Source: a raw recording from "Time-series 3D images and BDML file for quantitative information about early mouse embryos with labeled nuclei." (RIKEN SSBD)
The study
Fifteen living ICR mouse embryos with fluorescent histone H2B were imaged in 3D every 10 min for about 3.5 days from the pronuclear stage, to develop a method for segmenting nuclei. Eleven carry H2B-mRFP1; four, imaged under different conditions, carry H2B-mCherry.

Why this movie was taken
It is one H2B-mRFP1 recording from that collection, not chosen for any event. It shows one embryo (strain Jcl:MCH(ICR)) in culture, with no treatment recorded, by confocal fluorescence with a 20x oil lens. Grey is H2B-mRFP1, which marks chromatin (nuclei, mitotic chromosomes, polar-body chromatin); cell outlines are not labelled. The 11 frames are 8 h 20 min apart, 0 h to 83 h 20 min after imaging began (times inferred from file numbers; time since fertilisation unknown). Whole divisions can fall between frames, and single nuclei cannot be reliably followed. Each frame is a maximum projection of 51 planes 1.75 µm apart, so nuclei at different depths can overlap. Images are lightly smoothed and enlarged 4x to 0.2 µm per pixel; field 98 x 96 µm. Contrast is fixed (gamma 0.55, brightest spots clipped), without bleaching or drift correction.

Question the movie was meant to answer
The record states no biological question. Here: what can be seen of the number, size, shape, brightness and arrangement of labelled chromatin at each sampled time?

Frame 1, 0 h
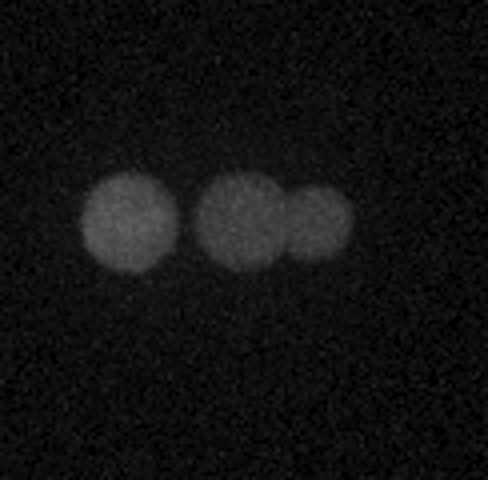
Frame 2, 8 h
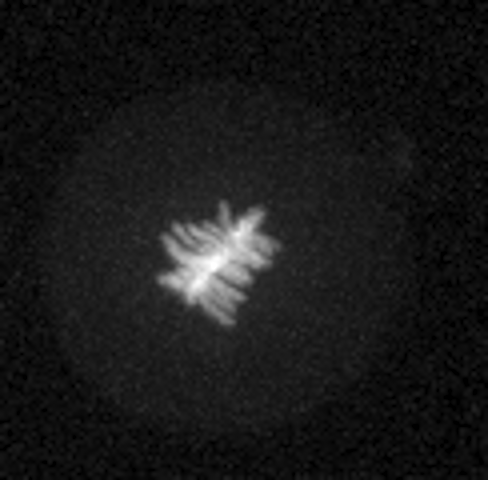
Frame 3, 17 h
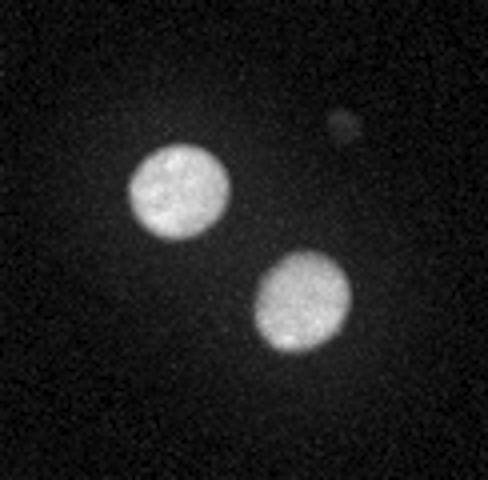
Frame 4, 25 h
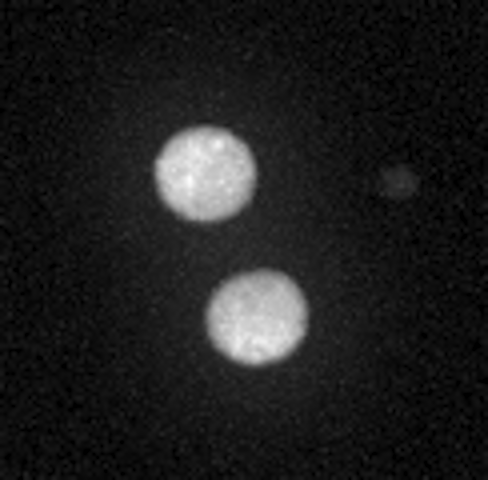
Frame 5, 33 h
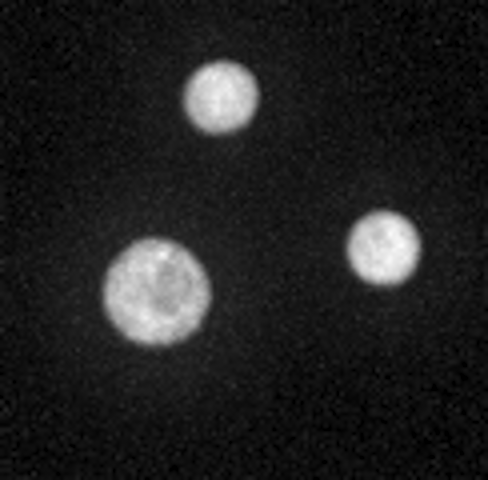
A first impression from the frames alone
Zygote with three pronucleus-like bodies, possibly triploid; sizes lean weakly toward a second sperm. Seen: three smooth bodies of about 20, 20 and 15 µm with similar brightness at 0 h. All are gone at 8 h, when one chromosome plate is present. A separate, much dimmer and smaller body appears at the edge by 17 h. Known: a mouse zygote normally has two pronuclei, and the male is usually the larger. Inference: two large and one small fits two male plus one female pronucleus (dispermy). A retained polar-body genome would more simply give one large and two small. The separate small body, if it is a second polar body, also argues against retention, but it could be a first polar body. One parental genome split between two envelopes remains possible, so ploidy is unproven.

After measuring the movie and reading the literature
One mouse zygote shows three pronuclei, not two
One of the four mouse embryos examined, which its makers reported as slow and failing to form a blastocyst, began with three pronucleus-like bodies whose total volume was about one and a half times that of two normal siblings; an extra parental genome, perhaps from a second sperm, is likely but untested.

Untested first: no chromosome count, parental mark, z-stack or 10-min sequence was available, so ploidy, sperm number and the breakdown of each envelope are inferred. The one DNA-like measure, H2B amount, showed no excess.

A normal mouse zygote has two pronuclei, usually a larger male and a smaller female. In 1 of 4 movies, embryo03, three pronucleus-like bodies are seen at 0 h. Circle fits give 18.8, 18.7 and 14.6 um; two siblings give 19.3 plus 15.3 and 18.7 plus 16.0 um. The fourth movie, embryo10, shows one resolved disc. Summed volume is 1.52 times the two controls, 1.46-1.59 across thresholds and fits. The reader's count holds; 'similar brightness' holds for two of three bodies. Maximum projection can hide or overlap bodies, but would not make a third smooth rim.

The small body is unlikely to be a polar body: control polar bodies are about 9 um and a tenth as bright as pronuclei, and this is 14-15 um and as bright as its neighbour. At 8 h all three are gone, one plate is present, and a separate faint spot lies at the edge through 25 h.

Two large plus one small fits two sperm better than a retained polar-body genome, which should give one large plus two small. Embryo03 lags both controls, so simple greater age is unlikely, though time since fertilisation is unknown. Against an extra genome: late 2-cell nuclei are only 1.21x in volume, H2B amount is not raised, no polar body was detected at 0 h, and the small body is below both controls. I put triploidy near 65% and dispermy near 50%; a split single genome remains a serious rival.

The matched source paper, PMC7575569, reports embryos 3 and 10 as the two that did not reach 16 cells, each with a '3-cell stage' over one day. The passages read give no cause and do not mention three pronuclei; figures and supplements were not seen, and Fig. 5a may plot the count. Here a true 3-cell stage in embryo03 lasted under 16 h 40 min, so the published duration may include pronuclei, a polar body or a missed nucleus. Embryo10 has the same long stage without three resolved pronuclei, which weakens the first option.

Three-pronuclear mouse zygotes are known (PMC8395835). What is left as new is a probable early label for one embryo used as an 'abnormal' example. Whether three pronuclei caused its failure is untested.

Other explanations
1) Digyny by retained second polar-body genome, about 15%. For: no polar body detected at 0 h; the later faint spot could be the first polar body. Against: simplest expectation is one large plus two small.
2) One parental genome split between two envelopes (diploid, like human '2.1PN'), about 20-25%. For: documented in human zygotes with a small third pronucleus; H2B amount not raised; 2-cell nuclei only 1.21x. Against: summed volume is 1.5x, if volume follows genome content, which is not tested here.
3) The small body is a polar body or outside the zygote, under 5%. Against: size and brightness unlike control polar bodies; nothing of that brightness remains beside the plate at 8 h.
4) Projection or processing artefact, under 3%. A maximum projection can overlap or hide bodies and change brightness with depth, but does not create a third separate smooth rim; circle-fit residuals are 0.2-0.5 um.
5) Altered nuclear scaling, aneuploid or diploid gamete: about 10%.

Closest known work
Nearest opened: PMC7575569 (selected passages and Methods), same dataset, reports embryo 3 as abnormal; left as new is only the pronuclear count of this embryo and its possible link to that label.
PMC8395835 (opened, selected passages): mouse IVF zygotes classed 1PN/2PN/3PN; 1PN were developmentally compromised compared with 3PN and 2PN. Same kind of zygote, so three pronuclei in mouse are known; it does not suggest that 3PN alone forces arrest.
PMC9126567 (opened, selected passages): human zygotes with two normal and one small pronucleus; blastocysts tested were diploid. Similar pattern, different species and cause.
PMC6972754 (opened, selected passages): H2B-mCherry imaging of ICR IVF embryos, 2PN used as the fertilisation check; no three-pronuclear case found in passages read.
PMC7864974 (opened, selected passages): pronuclear sizes; zygotes with other than two pronuclei excluded.
PMC8563290 (abstract only): rodent sperm centrosomes degraded.

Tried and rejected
Chromosome counting: 40 and 60 not separable. H2B amount as DNA measure: no excess, came out against an extra genome. Polar body at 0 h in embryo03: not detected. Greater age as sole reason for larger volume: unlikely but not excluded. Embryo10 as size control: unusable, circle-fit residual 1.4-1.6 um. The polar-body value for embryo01 at 17 h was mispositioned and not used. A last search on dispermic mouse embryos was refused at the search limit, so absence from print is weakly tested.

